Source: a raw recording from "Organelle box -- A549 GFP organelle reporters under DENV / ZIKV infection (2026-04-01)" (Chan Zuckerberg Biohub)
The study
Live A549 human lung adenocarcinoma cells, each well carrying one GFP-tagged organelle marker (SEC61B, TOMM20, EEA1 or CLTA), were imaged uninfected or after Dengue or Zika virus was added. For EEA1 there are 17 Zika fields (wells C5, C6), 17 Dengue fields (C3, C4) and 16 uninfected fields (C1, C2). Fields of one well may overlap and are not independent replicates.

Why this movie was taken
It is one of many fields collected to follow organelles and cell shape over time under each condition; it was not chosen for what it shows. Left: EEA1-GFP (early endosomes), maximum projection that may not span the whole cell depth, gamma 0.7, brightest parts can saturate. Right: label-free phase, one plane, reconstructed from brightfield. Both panels show the same field; spinning-disk confocal; 0.352 µm per pixel. Four frames, at 0, 6, 12 and 18 h after the first frame; filming began a few hours after virus was added, dose not given. No channel reports which cells are infected. Cells can move, divide or detach unseen between frames; bleaching, drift and focus are uncorrected.

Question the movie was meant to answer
In a Zika-exposed well, do the EEA1-GFP signal, cell shape or cell coverage change over 18 h, and if so how?

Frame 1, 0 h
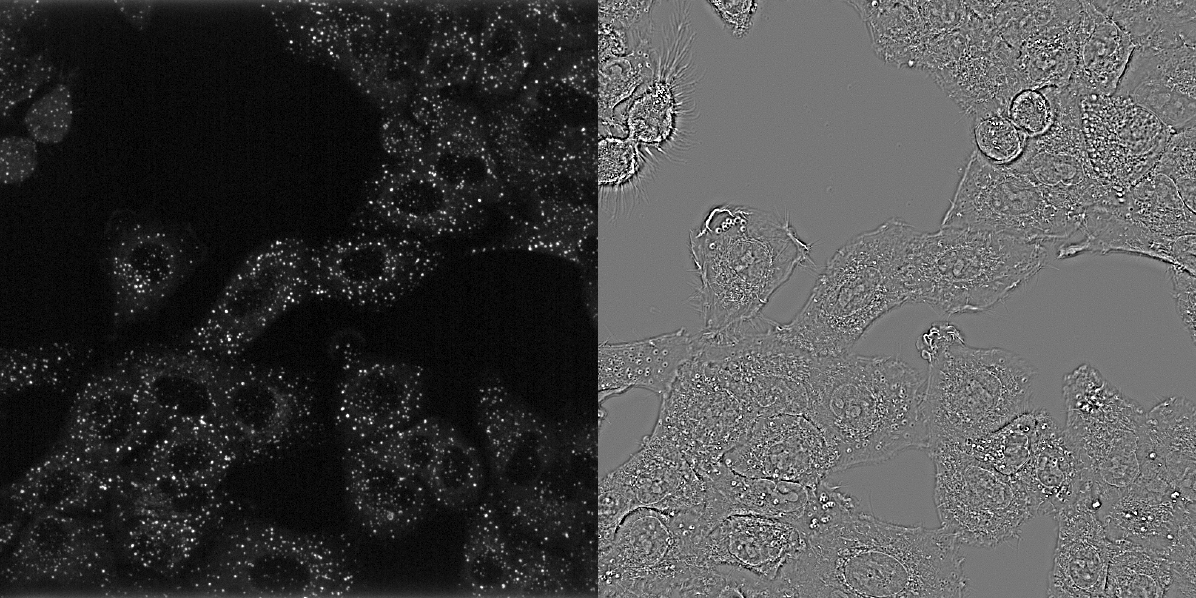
These A549 epithelial cells are sorting internalised cargo through early endosomes, which EEA1-GFP marks. EEA1 is recruited by active Rab5 and the lipid PI3P and tethers endosomes so they fuse; cargo then recycles to the surface or moves on toward lysosomes. In Vero cells, Zika enters by clathrin-mediated endocytosis, meets EEA1 endosomes within about 10 minutes and fuses from acidic late endosomes (PMC6500006); from other work it then replicates on ER membranes. Because filming began hours after virus was added, much of the first entry has probably already happened, so the movie mainly probes how endosomes and cells fare as any infection proceeds.

At this point the endosome system looks ordinary. Most cells hold many separate puncta spread through the cytoplasm around dark nuclei, over a faint haze that is probably cytosolic EEA1; a rare ring about 2.5 µm across suggests one enlarged endosome. Most cells are flat and joined in islands, with open substrate over roughly a quarter of the field. A few carry ruffled, vesicle-rich edges, consistent with active membrane and perhaps macropinocytosis, and one flat cell in the upper island is packed with coarse granules. Two rounded cells at the left edge, joined side by side and bristling with retraction fibres, have the strongest diffuse GFP. A second rounded pair sits on the upper island but keeps dense puncta over ordinary haze. Both come as matched pairs, so recent division is likelier than early detachment, though neither is excluded. Nothing here identifies infected cells, so this is the baseline.

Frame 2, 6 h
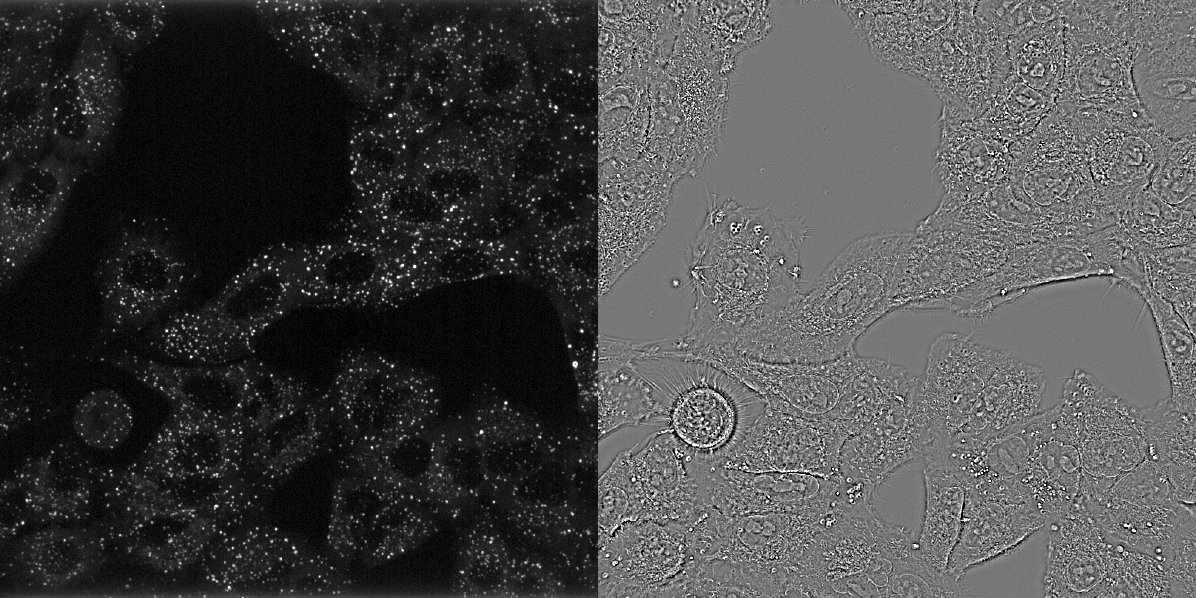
The culture is still growing and spreading, with no sign of cell loss at 6 h: cells now cover about 82% of the field, up from about 73%. Two flat, well-attached cells occupy the left edge where the rounded pair sat. They carry unusually strong diffuse EEA1-GFP, as that pair did, so they are probably the same cells respread. The rounded pair on the upper island has also given way to flat neighbours. This favours division and respreading over early detachment, although six unseen hours mean migration could have replaced some cells. A newly rounded cell in the lower-left island, anchored by radial retraction fibres, is probably in mitosis: diffuse GFP fills most of it and the clear nuclear shadow of flat cells is gone. It holds sparse fine puncta, and its haze is no stronger than the thick perinuclear cytoplasm of flat cells.

Early endosomes remain numerous and separate, so EEA1 recruitment, and presumably Rab5 and PI3P, persists. One cell bordering the central opening holds a bright EEA1 ring about 2 µm across that coincides with a phase-visible vesicle, probably a single enlarged early endosome. The elongated central cell gathers puncta at one end, and the cell jutting into the large opening keeps its large vesicles, consistent with ordinary microtubule-based traffic and membrane uptake. Neither widespread endosome swelling nor a cytopathic effect is evident, but this cannot tell whether Zika is replicating.

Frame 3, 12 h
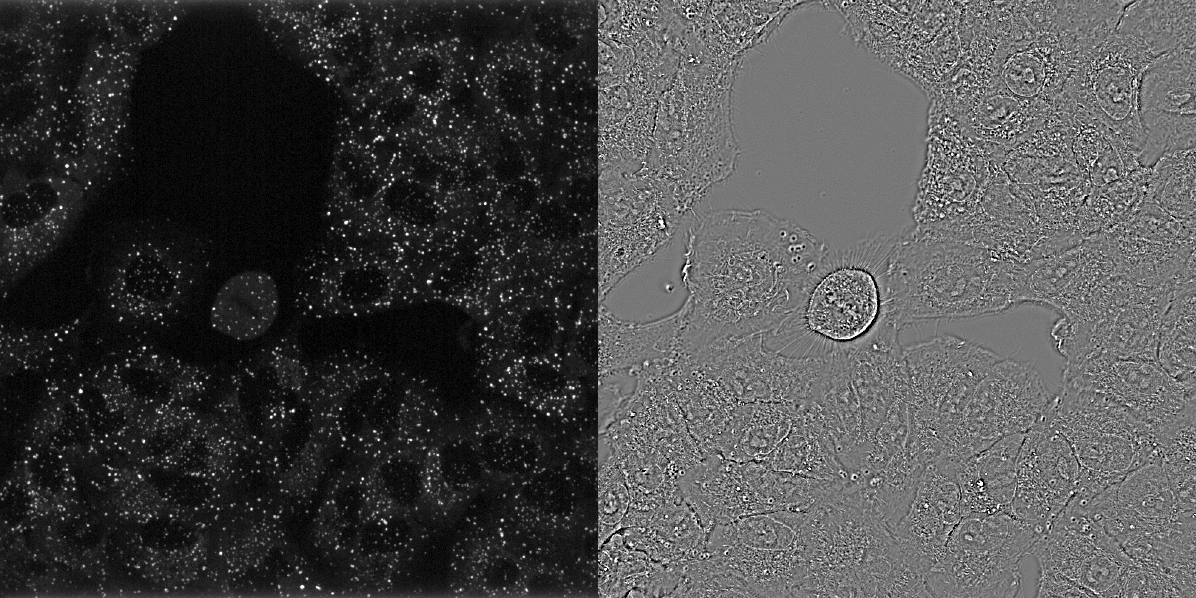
The cells are still proliferating and closing the sheet, the opposite of what a spreading cytopathic effect would do; cover is now about 89%. The lower opening has shrunk to a narrow pocket as neighbours advance and the lower island fills in; its remaining right edge is ruffled, suggesting active protrusion. The large upper opening has lost about a fifth of its visible area. Flat cells now occupy the site of the 6 h rounded cell, which fits division and respreading, though its fate was not filmed.

Another cell has rounded where the elongated cell lay, probably that same cell. Retraction fibres still anchor it, and a dark band about 12 by 3 µm crosses its diffuse EEA1-GFP, the size expected of a metaphase plate excluding cytosol, so mitosis is likelier than death. Its endosomes remain separate puncta but hold a smaller share of its EEA1-GFP, roughly a third against over half in the elongated cell; a projection that misses part of this taller cell could contribute.

The cell jutting into the large opening, already joined to the island at its base, has spread a broad, thin lamella; its puncta sit mainly around the nucleus, leaving the thin margin sparse. Elsewhere endosomes stay numerous and dispersed, without general swelling or loss. Infection, if present, has not visibly disrupted this compartment.

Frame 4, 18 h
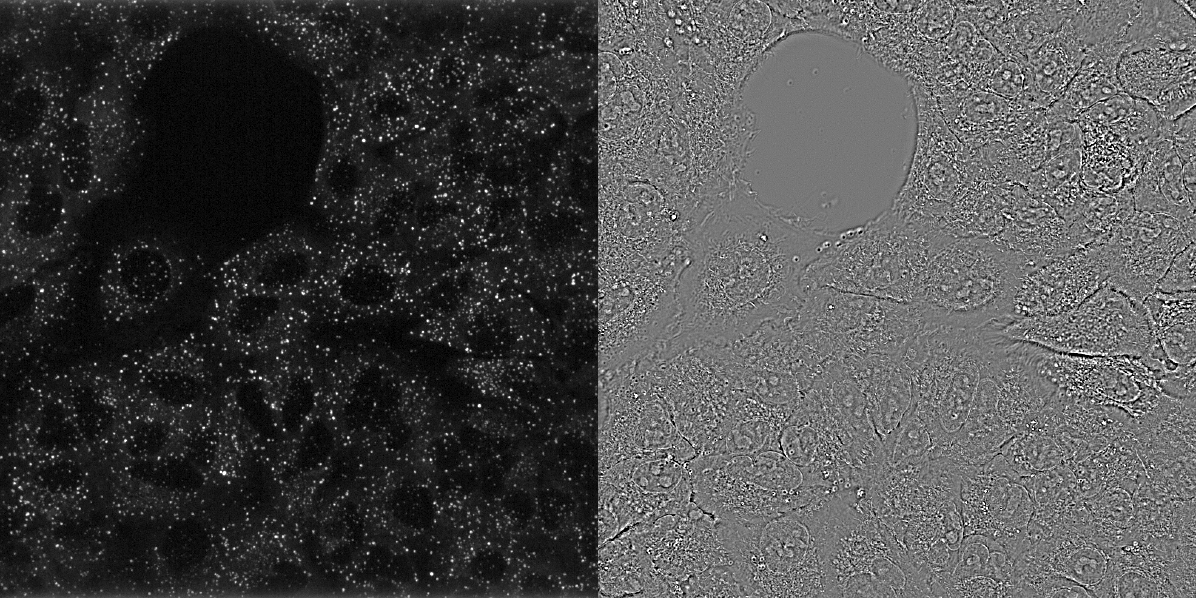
The A549 cells have nearly completed the sheet, covering about 94% of the field. Neighbouring cells have covered the smaller openings, and the large one has closed at its top and base, losing about a third of its area and its corners to leave a nearly round hole. Its smooth, inward-curving right rim suggests tension along the edge, perhaps from an actomyosin cable, while rough lamellae advance on the left; in other epithelia, concave edges close by purse-string-like movement and convex ones by crawling (PMC12527913).

Two adjacent flat cells, separated by a sharp border, now occupy the rounded cell's site. They are probably its daughters, supporting mitosis over death, although division itself went unseen; most of the EEA1-GFP there is again in dense puncta.

On the right, several cells have become compact and granular with sharp borders, and one shows fibres along its edge, probably retraction fibres. Crowding, migration or contraction could explain this. Similar compact, fibre-edged cells occur in an uninfected field at the same time, so the look is not specific to Zika; early viral damage cannot be excluded, but no detachment is evident.

Early endosomes remain abundant, separate puncta, without consistent swelling, clustering or loss, though one compact cell packs fine puncta densely. Over 18 h, coverage clearly rises while EEA1 organisation broadly persists. This argues against widespread cytopathic damage in this field but not against infection: in another study, Zika left wild-type A549 confluency unaffected even after six days at a low dose (PMC7349056).

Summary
A549 cells sort internalised cargo through early endosomes, where active Rab5 and PI3P recruit EEA1 to tether and fuse membranes. At 0 h, flat islands with open substrate between them held many separate EEA1-GFP puncta, and rounded pairs sat at the left edge and on the upper island. By 6 h flat cells occupied both sites, those at the left edge still carrying unusually strong diffuse GFP, and another cell had rounded in the lower-left island. At 12 h flat cells filled that site too, and a further cell had rounded centrally, with diffuse EEA1-GFP, residual puncta and a 12 by 3 µm dark band that may be condensed chromosomes. By 18 h two adjacent flat cells, probably its daughters, occupied the site.

Growth, migration and spreading together probably closed the sheet: cover rose from about 73% to 82, 89 and 94%, leaving one nearly round hole. Endosomes stayed numerous and punctate, sparser in thin lamellae. A few compact, granular cells appeared on the right at 18 h, without evident detachment.

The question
This movie answers the descriptive question. Coverage clearly rises. Cell shape changes mainly through reversible-looking rounding (0, 6 and 12 h, with flat cells at the same sites later) and spreading; the compact cells at 18 h remain unexplained. EEA1-GFP shows no consistent swelling, clustering or loss: puncta per covered area go from about 61 to 69 per 1000 µm², with typical punctum contrast unchanged, although focus and bleaching are uncorrected. Three uninfected fields from two wells behave alike, with cover rising from 53–70% to 70–96% and puncta from 53–65 to 65–71 per 1000 µm². They also show rounding, granular or compact cells and smooth-rimmed holes, so nothing here stands out as a Zika effect. So few fields cannot exclude a small one, and infected cells are not identified. Widespread cytopathic damage is unlikely in this field by 18 h, but this does not argue against infection, since wild-type A549 confluency was unaffected six days after low-dose Zika in another study (PMC7349056).

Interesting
1. In the cells rounded at 6 and 12 h, puncta hold only about a third of the EEA1-GFP, against over half in the elongated cell before rounding and in its probable daughters. The haze is hardly above that of thick perinuclear cytoplasm in flat cells, and the upper rounded pair at 0 h kept a normal punctate share, so rounding alone may not explain it. EEA1 may partly leave endosomes in mitosis, or the projection may miss endosomes in taller cells. Low confidence; test with a DNA dye, frequent full-depth z-stacks and a PI3P probe.

2. Phase-visible vesicles in the cell jutting into the large opening (0 to 12 h) lack matching bright EEA1 rings. They could be macropinosomes before or after their EEA1 stage, or other vacuoles. By contrast, a 2 µm EEA1 ring at 6 h, in a cell bordering the central opening, does coincide with a phase vesicle. The 2.5 µm ring at 0 h lies inside a flat cell; a separate, far larger faint arc at 0 h only follows a ruffle. A similar bright ring occurs in an uninfected field. Low to moderate confidence; test with fluorescent dextran, Rab5 and LAMP1 markers, and the macropinocytosis inhibitor EIPA.

3. The last hole loses its corners between 12 and 18 h without becoming less elongated (long-to-short ratio stays near 1.2), with a smooth right rim and a rougher left one. Contractile tension and lamellar crawling may act together. Moderate confidence in the shape, low in the mechanism; test with F-actin and myosin imaging, laser cuts of the rim and Rac or myosin inhibition.

